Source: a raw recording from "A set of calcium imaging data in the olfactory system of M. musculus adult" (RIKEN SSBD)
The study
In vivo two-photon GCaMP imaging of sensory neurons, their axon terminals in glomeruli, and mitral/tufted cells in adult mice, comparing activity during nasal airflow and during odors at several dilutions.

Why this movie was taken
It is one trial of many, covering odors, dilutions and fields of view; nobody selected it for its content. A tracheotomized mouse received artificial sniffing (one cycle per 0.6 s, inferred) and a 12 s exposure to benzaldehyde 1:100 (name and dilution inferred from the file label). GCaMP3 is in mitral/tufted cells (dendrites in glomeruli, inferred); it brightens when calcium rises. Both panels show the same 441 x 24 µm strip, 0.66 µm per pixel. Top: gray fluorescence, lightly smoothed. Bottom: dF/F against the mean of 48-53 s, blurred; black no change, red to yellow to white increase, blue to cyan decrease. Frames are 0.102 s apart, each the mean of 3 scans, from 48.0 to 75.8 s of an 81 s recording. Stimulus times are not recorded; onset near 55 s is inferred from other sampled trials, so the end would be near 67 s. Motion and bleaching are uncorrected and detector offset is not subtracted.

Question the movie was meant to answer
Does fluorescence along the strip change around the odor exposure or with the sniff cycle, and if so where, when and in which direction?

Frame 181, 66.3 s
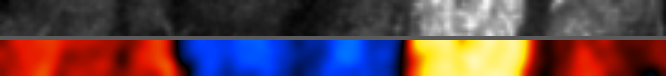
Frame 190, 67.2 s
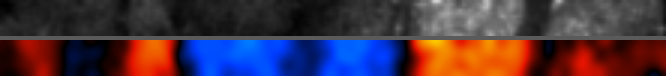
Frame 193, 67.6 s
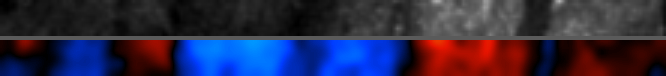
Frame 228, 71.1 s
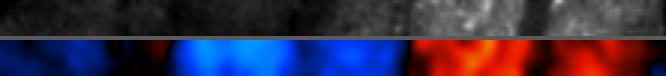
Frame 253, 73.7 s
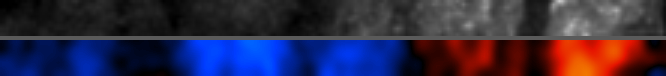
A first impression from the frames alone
Leader bursts stop for about a cycle, then grow back before declining: not a simple odor washout. Seen: after the last large burst at 66.7 s the next one is missing, a weak rise appears at 67.9 s, and sniff-timed bursts are largest around 69.2-69.8 s before falling to about 28% by 73 s. A monotonic clearance of benzaldehyde should give its largest residual burst first. Inference: possibilities are a brief flow interruption when the valve switches, off-inhibition by granule or periglomerular cells that decays over 1-2 s, recovery of adapted sensory axons, or odor desorbing from mucus or tubing after a delay. Before odor this glomerulus barely followed the sniff.

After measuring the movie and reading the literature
After an odor stops, sniff responses dip, then rebound
When a 12-second benzaldehyde puff ends, the most strongly excited smell-processing cluster in this strip of a mouse's brain skips about one sniff and then answers later sniffs with bursts that grow before partly fading, in four of four recordings of the same place, for a reason that the recordings cannot settle.

Missing tests first: there is no odor or flow record, blank valve trial, other dilution or sensory-axon movie, so what follows establishes an event, not its cause.

During benzaldehyde the brightest glomerulus in this strip bursts on each artificial sniff. When the odor ends, near 67 s, it does not simply fade. After the last full burst at 66.8 s the expected next one is absent, the one after is small, later ones are larger, and then they partly fade. Relative to the odor period, the missing, next and third sniffs reach 6, 22 and 39%.

The same order holds in 4 of 4 movies of this field and in 16 of 16 quarter-regions of the glomerulus. The missing sniff measures 2-6%, no more than the pre-odor floor of 5-7%. Indicator decay could hide a weak burst, so I injected artificial ones: a burst of 40%, the later size, stood out in the raw trace in 4 of 4 movies. One of 10% would be missed. The later fall is to about 60-74% of the maximum, not to 28%.

The sniff clock does not pause: period and phase continue. The post-odor bursts are 5-12 times the leader's pre-odor sniff modulation, so they are not just the usual air response. Two air-following glomeruli stay mostly suppressed for about five seconds or more, so odor or inhibition outlasts the valve.

Three results speak against an easy reading. First, in 4 of 4 movies the last burst comes 11.60 s after onset, and onset falls at nearly the same sniff phase. The missing burst is thus always the first sniff after inferred closure, and a plumbing effect would repeat just as exactly. Second, the neighbouring region L2, also excited by odor, shows no growth in 4 of 4 movies; this weakens both a general recovery and a simple return of odor. Third, L2 shifts by about 0.4 cycle relative to the leader at offset, and the leader's map changes to a varying degree, so the post-odor drive is not simply a weaker odor response. Region L dips and returns to its ordinary pre-odor level, which needs no residual odor.

I favour residual odor acting on a pathway recovering from adaptation or inhibition (about 50%, inferred). Delivery alone remains at about 30%. Averaging, clipping or excerpting cannot make the gap.

The nearest paper opened, PMC13066794, establishes lasting post-odor activity in mitral/tufted glomeruli. What is left as new is the sniff-resolved gap and regrowth in one glomerulus. The probable source paper could not be read and may show it.

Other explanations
1. Delivery timing alone: one cleaner sniff after closure, then odor desorbing or seeping back. About 30%. For: last burst peaks 11.60 s after onset in 4 of 4 and onset phase is 0.55-0.63, so the valve looks sniff-locked and plumbing would repeat exactly. Against: returning odor should also make L2 grow; instead L2's own-clock modulation mostly declines after its last odor burst (first, third, sixth sniff: 92/67/75, 63/50/38, 54/30/39, 56/52/43%). This is weak, because L2 changes phase and receptor sensitivities may differ.
2. Sniff clock paused or reset: about 3%; phase and period continue. One-cycle loss of flow without a clock reset: about 8%; no clean flow readout at that sniff, since C and D are suppressed and R is too noisy.
3. Ordinary air response returning: about 5% for the leader. It fits region L: L's dip (6-13% for one or two sniffs) goes below its pre-odor level (15-28%) and returns to about it (4 of 4).
4. Missing burst only masked by indicator decay: under 3% for a burst of the later size (injection control).
5. Image artefact: under 1%. Averaging three scans still leaves about six frames per sniff; the gray panel is only lightly smoothed; the excerpt runs unbroken through offset. Up to 10-20% of leader pixels clip in the worst frame during odor, 0% after 67.1 s; clipping can alter the % scale, not create the gap or regrowth.

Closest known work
Nearest opened: PMC13066794 (passages read): mitral/tufted glomerular imaging in mice, PID-verified 5 s odor, OFF responses anticorrelated with ON and long-lasting; suggests release from inhibition, says adaptation may contribute. Same: post-odor activity in glomeruli. Left as new: sniff-by-sniff gap and regrowth in an ON glomerulus, not seen in the passages read (figures not seen).
PMC4585128 (passages read): 30 s odor reduces glomerular responses for minutes through peripheral adaptation. Differs: probed at 1 min or later, not 1-2 s.
PMC3578271 (passages read): juxtaglomerular OFF cells, a possible source of offset inhibition; other cells, not sniff-resolved.
PMC7378796 (passages read): sniff-locking of axons and mitral/tufted cells; no offset match found.
Patterson et al. 2013 PNAS 'odor afterimage' (cited in PMC13066794; not opened, not found by): a lead only.

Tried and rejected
Sniff-clock pause: rejected by continuous period and phase. Masking by indicator decay: rejected for bursts of the later size by four decay constants and injection. Single-trial accident or one-spot effect: rejected, 4 of 4 movies and 16 of 16 subregions. My first-draft claim that L2 shares the gap: withdrawn after measuring L2 on its own clock. My first-draft clipping figure (1.5%) came from sampled frames only; the worst frames reach 10-20% during odor, none after offset. R as flow control: too noisy (fit R2 0.01-0.18). Post-odor versus baseline maps: r 0.17-0.69, baseline map near noise, inconclusive. No relevant passage: PMC10957668, PMC3027679.

